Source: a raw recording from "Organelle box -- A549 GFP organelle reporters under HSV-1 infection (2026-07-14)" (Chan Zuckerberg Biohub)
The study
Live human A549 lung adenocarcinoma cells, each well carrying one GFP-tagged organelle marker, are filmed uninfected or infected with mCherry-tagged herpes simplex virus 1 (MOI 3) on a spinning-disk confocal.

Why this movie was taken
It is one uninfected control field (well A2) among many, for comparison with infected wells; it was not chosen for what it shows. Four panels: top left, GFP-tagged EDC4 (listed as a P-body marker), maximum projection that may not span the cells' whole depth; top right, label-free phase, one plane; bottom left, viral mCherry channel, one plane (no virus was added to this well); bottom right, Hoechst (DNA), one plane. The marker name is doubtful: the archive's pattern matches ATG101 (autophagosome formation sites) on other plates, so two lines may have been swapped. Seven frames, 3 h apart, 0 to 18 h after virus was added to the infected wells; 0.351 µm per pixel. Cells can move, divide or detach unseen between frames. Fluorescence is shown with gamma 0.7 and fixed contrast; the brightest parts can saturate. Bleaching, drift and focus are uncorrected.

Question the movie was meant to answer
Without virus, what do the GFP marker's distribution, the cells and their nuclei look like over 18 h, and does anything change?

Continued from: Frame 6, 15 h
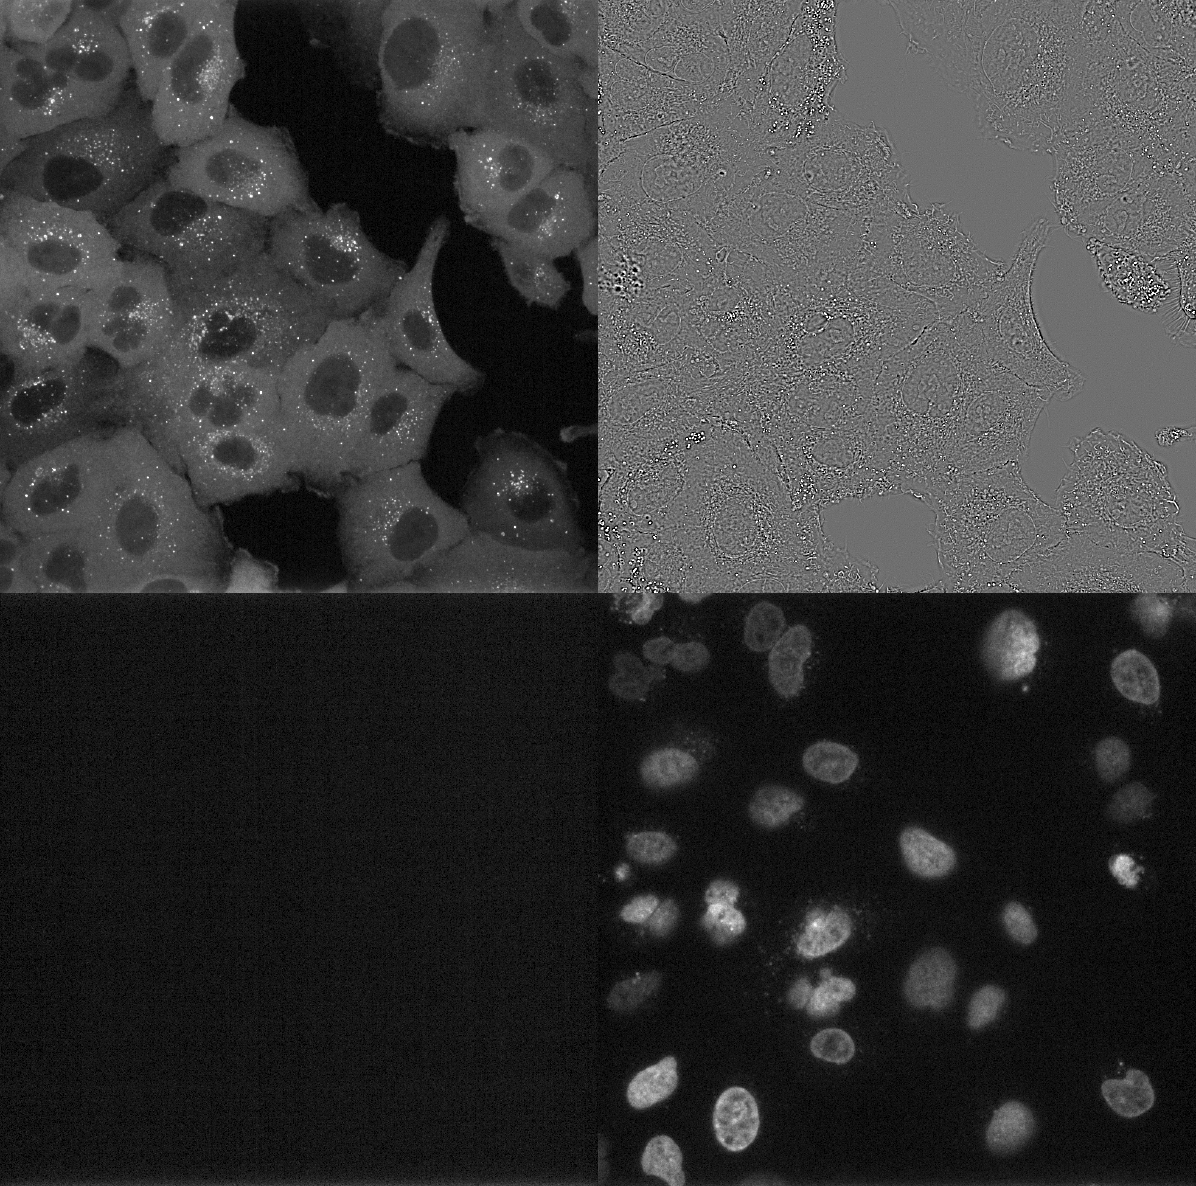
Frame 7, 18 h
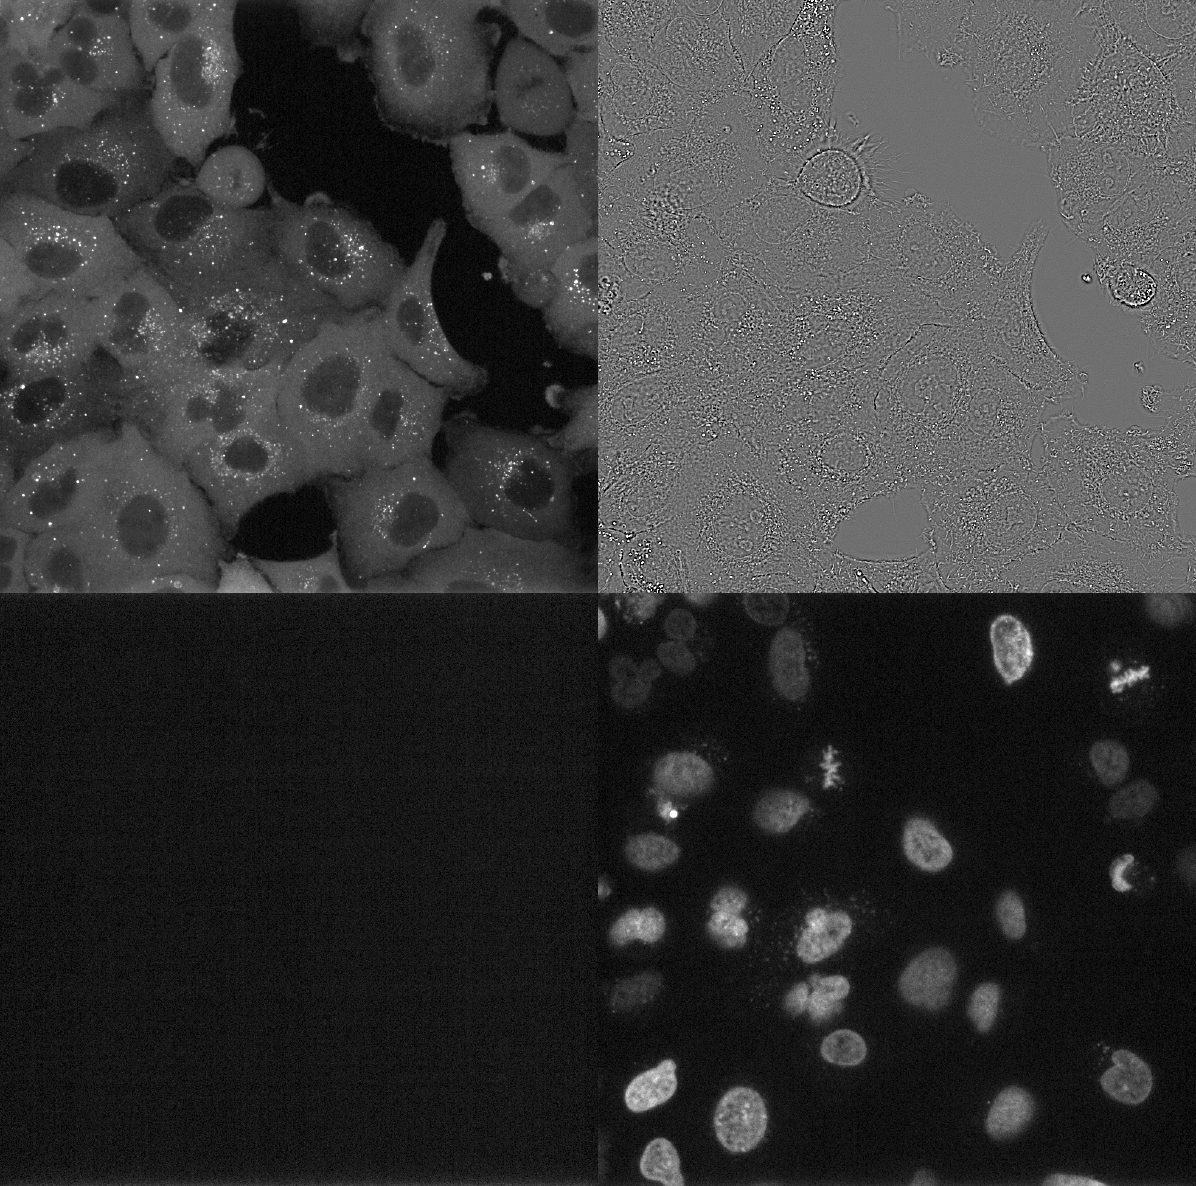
Two cells have entered mitosis, showing directly the stage earlier divisions implied. At the top of the central patch, a spread cell has rounded up with its chromosomes in an edge-on metaphase plate, and fine retraction fibres radiate from it in phase. A large cell at the upper right also has a plate, with DNA lying off it that may be chromosomes still congressing.

With the nuclear envelope broken down, diffuse marker now surrounds the chromosomes in both cells. Clear puncta have fallen from 26 to 10 in the first cell and from 24 to one in the second, though faint, small ones persist in both. Loss is therefore partial and present by metaphase, unless taller cells hide puncta from the projection. P-bodies labelled for EDC4 (Hedls) and other components disperse in mitotic U2OS cells (PMC3534667), so the survivors may be something else, but the marker's identity stays unresolved.

The once-knobbly cell has lost its teardrop shape and rounded again, and its DNA is a crescent, typical of apoptotic chromatin; it may be dying after a failed mitosis. Neighbours now press against it, possibly beginning to engulf it. Bright condensed DNA is back in the left-hand patch, now beside a nucleus, so degradation was not complete if it is the same body. mCherry stays empty: over 18 h, uninfected cells kept dividing, spreading and occasionally dying, while interphase cells kept their puncta.

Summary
These uninfected A549 cells held the GFP marker in two exchanging or coexisting pools: a diffuse cytoplasmic pool excluded from interphase nuclei, and puncta gathered mostly near nuclei. From 0 to 18 h, spreading and dividing cells joined into a sheet, and open substrate shrank from about 43% to 17% of the field. The spindle-shaped cell lost its long process by 9 h.

Cells kept cycling. One division probably occurred by 6 h, and daughters appeared at 9 h and 12 h. The 9 h pair began with compact chromatin and few puncta; chromatin then decondensed and puncta returned within 3 h. The pairs seen at 6 h and 12 h already had clustered puncta when first seen. At 18 h, two cells in metaphase had diffuse marker around their chromosomes and far fewer clear puncta than at 15 h.

One rounded, blebbing cell kept ring-like or clumped DNA from 0 to 9 h, spread into a teardrop at 12 and 15 h, then rounded with crescent DNA at 18 h: probably a failed mitosis followed by death. Condensed DNA in the left-hand patch came and went (bright at 3, 9 and 18 h), so its fading shows no degradation.

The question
Partly answered. Without virus, most interphase cells kept diffuse marker and perinuclear puncta from 0 to 18 h, with wide variation between cells. Most nuclei stayed oval or lobed with no field-wide change; Hoechst sharpened after the blurred 0 h frame, which is mainly focus. What changed was local: division (by 6, 9, 12 and 18 h), spreading and death. The mCherry channel stayed empty.

Detected puncta per field stayed near 1,340, so their density fell as cells covered more area, from about 56 to 38 per 1000 µm²; bright ones fell most, from 25 to 15 by 3 h and 11 by 18 h, while the diffuse pool dimmed by about a fifth. Three other uninfected fields also ended lower. Focus and bleaching are uncorrected, so biology need not be the cause. The movie can't tell EDC4 from ATG101.

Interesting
1. Puncta fell at mitosis: from 29 to three or four per daughter (6 to 9 h), and from 26 and 24 to 10 and one at metaphase (15 to 18 h). The 9 h pair regained them by 12 h. Small puncta persist in mitotic cells here and in two other uninfected fields. In other work P-bodies vanish in mitosis (PMC3534667), and autophagosome initiation is reported as repressed (PMC7138195) or mitotic autophagy as promoted (PMC7282624). Moderately sure, since rounding and the projection may hide puncta. Test with full-depth imaging every few minutes, staining for DCP1A or LC3, and genotyping the line.

2. Small Hoechst-positive specks surrounded certain nuclei, especially a central cell with a lobed nucleus (3 to 18 h). They could be mitochondrial DNA, engulfed debris, dye in lysosomes or mycoplasma. They don't consistently coincide with marker puncta. I am confident they persist, but not of their origin. Test with mitochondrial, LAMP1 and DNA antibody staining, plus mycoplasma PCR.

3. The rounded cell respread after at least 9 h with condensed DNA, and the marker was excluded from that DNA at 15 and 18 h. Mitotic slippage followed by apoptosis is my best guess; slow death throughout, with the cell pulled by neighbours, remains possible. Test with a live caspase-3/7 reporter, cyclin B1 and lamin reporters, and a membrane marker in neighbours. Such deaths need counting before any are blamed on HSV-1.

